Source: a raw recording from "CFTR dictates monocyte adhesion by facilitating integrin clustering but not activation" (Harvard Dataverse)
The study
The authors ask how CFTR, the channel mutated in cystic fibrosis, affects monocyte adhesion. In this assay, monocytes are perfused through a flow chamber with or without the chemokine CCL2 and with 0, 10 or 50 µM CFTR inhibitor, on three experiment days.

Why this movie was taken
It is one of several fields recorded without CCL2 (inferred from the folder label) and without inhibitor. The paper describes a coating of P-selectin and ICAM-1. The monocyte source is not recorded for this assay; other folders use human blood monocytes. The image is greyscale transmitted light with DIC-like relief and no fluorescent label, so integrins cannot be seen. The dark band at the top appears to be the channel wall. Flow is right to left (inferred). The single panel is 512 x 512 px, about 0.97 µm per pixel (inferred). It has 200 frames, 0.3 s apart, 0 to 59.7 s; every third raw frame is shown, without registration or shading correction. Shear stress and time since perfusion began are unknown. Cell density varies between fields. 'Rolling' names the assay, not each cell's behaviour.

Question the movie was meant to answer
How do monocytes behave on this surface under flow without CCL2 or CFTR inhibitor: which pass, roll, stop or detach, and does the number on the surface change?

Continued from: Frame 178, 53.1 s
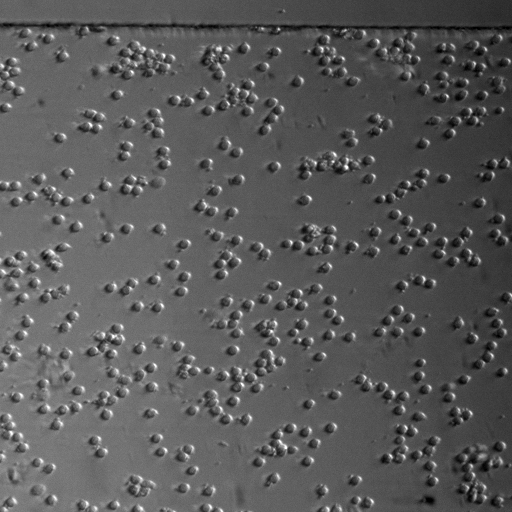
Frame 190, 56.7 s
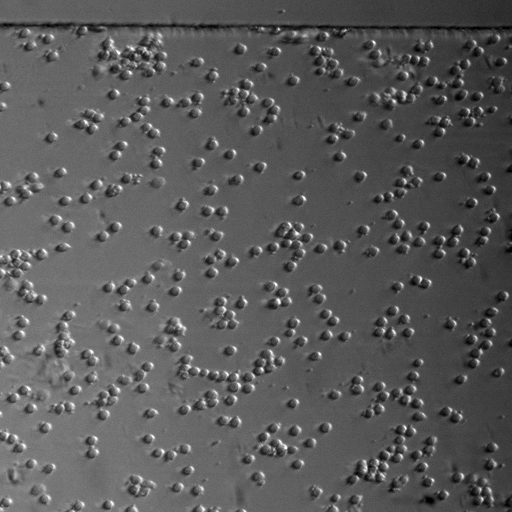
Release without recapture does occur: once a clump is fully freed, resident monocytes along its path may not catch it. The mid-field clump that had slowed beside a resident creeps only slightly until 54.3 s, then is torn away: it is a stretched blur about 120 µm downstream at 54.6 s and another 130 µm on at 54.9 s. At 400–450 µm/s it is probably unbound, and bound monocytes along its track stay in place. The resident also stays on the floor, rolling at about 4 µm/s, so that contact delayed the clump but did not hold it.

Elsewhere capture wins. Near the wall, a clump reaches a resident raft by 54.3 s and is retained as the raft crowds. A blurred upstream group sharpens, slows and opens beside residents after about 100 µm. In the lower downstream area, a heap slides at about 9 µm/s, speeds up after 56.1 s, then strings onto a nearly still pair, shedding cells.

The tapered monocyte stays fixed as the adjacent group slips about 25 µm past. One compact lower cluster and the other's core hold. Arrivals offset this loss, so the number stays near 390.

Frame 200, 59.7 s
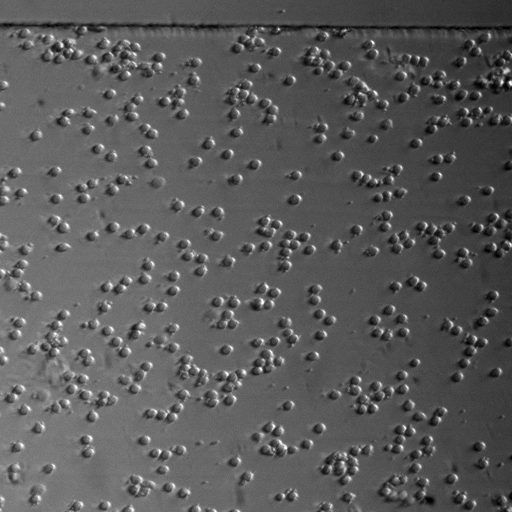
The balance between failing and re-forming bonds persists to the end of the recording. The crowded raft near the wall heaps up by 57.3 s, then unrolls; its leading cells advance about 70 µm into a separate group while others stay behind. In the lower field, an upstream heap blurs around 58.2 s and re-forms by 58.8 s about 25 µm downstream, then slows. Probably drag breaks clustered P-selectin bonds, and cells brought back to the floor make new ones.

A small group near the tapered monocyte also releases around 57.6 s, but its cells stop within about 15–20 µm, bridging residents into a loose row. Beside the tapered cell, the downstream group blurs and thins by 59.7 s, yet that cell neither moves nor spreads. It belongs to a held minority: about 40 monocytes, some 11%, have kept their place since about 7 s without CCL2. Resting integrins may hold them, or integrins switched on by the coating itself, since in neutrophils P-selectin binding to PSGL-1 can activate β2 integrins locally within a second (PMC9692129). Longer-lived selectin attachment remains possible.

Singles still creep at 0–5 µm/s. The surface population turns over but ends near 390 cells, against about 350 early on, a modest gain supplied from upstream.

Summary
Monocytes arrive from the flow, hold the coating weakly, slip and are caught again. From 0.0 s about 350 are already on the floor. Most singles creep downstream at 0–5 µm/s (median about 1.3), some briefly at 5–11 µm/s, which fits P-selectin bonds breaking behind and forming ahead. Clumps behave differently. They stick, break loose at tens to over 200 µm/s, and often stop again within a second (6.9–9.3, 26.1–27.9, 42.6–44.1 s). Probably drag is shared among the few cells touching the floor, so one failing bond overloads the next. Clumps that spread into rafts often hold for a time, but can still fail (about 14 to 20 s; 29.4 to 31.5 s). Resident monocytes brake arrivals, but some are apparently swept away (36.0, 41.4, 49.2 s). Some clumps leave the field altogether (39.0 s; 54.6–54.9 s, at over 400 µm/s). A minority, about 11%, stay fixed from 7 s to the end, including one compact lower cluster and a tapered monocyte. Arrivals upstream slightly exceed departures, and no widespread spreading appears.

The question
The movie answers much of it. Without CCL2 or inhibitor, most single monocytes roll slowly with pauses; clumps slide, tumble, detach and are often recaptured. Few cells clearly pass without contact; brief streaks suggest some do (3.9 s). About 40 of 350 cells do not move between 7 and 60 s. Their holding without CCL2 fits resting integrins, or integrins activated through PSGL-1, as reported for neutrophils on P-selectin (PMC9692129), but integrins and bonds are invisible. The surface number is steady near 350 until about 30 s, then rises to about 390, mainly upstream. Two other fields without CCL2 from the same day went from about 380 to 240 and from 380 to 450, so no trend is typical. Between 30 and 60 s, 12% of cells stayed in place here, 21% and 7% in those two fields, and 86% in one field with CCL2. That fits CCL2 arresting most cells, although only one such field was compared. Shear is unknown, and nothing here tests CFTR.

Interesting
1. Clumps fail and recover collectively. Heaps tend to release and rafts to persist, so adhesion per cell may depend on group shape. I am confident of the behaviour, less so of the cause. Test: track single cells and clumps at several shear stresses, blocking L-selectin or PSGL-1, and compare with dispersed suspensions.

2. Several long-held cells and groups, including the compact lower cluster, carry small attached bodies. These could be platelets supplying extra P-selectin, or fragments marking damaged, sticky cells. Confidence is low, because some moving cells carry them too. Test: stain CD41 and a viability dye, deplete platelets, and compare dwell times.

3. One monocyte keeps its place from 0.0 to 59.7 s and tapers upstream from about 3 s, while neighbours roll past and clumps arrive beside it. It may be tethered at its rear, or already polarized. I am fairly sure it is held, not why. Test: block LFA-1, Mac-1 or P-selectin separately, image integrin-activation antibodies, and record for longer.

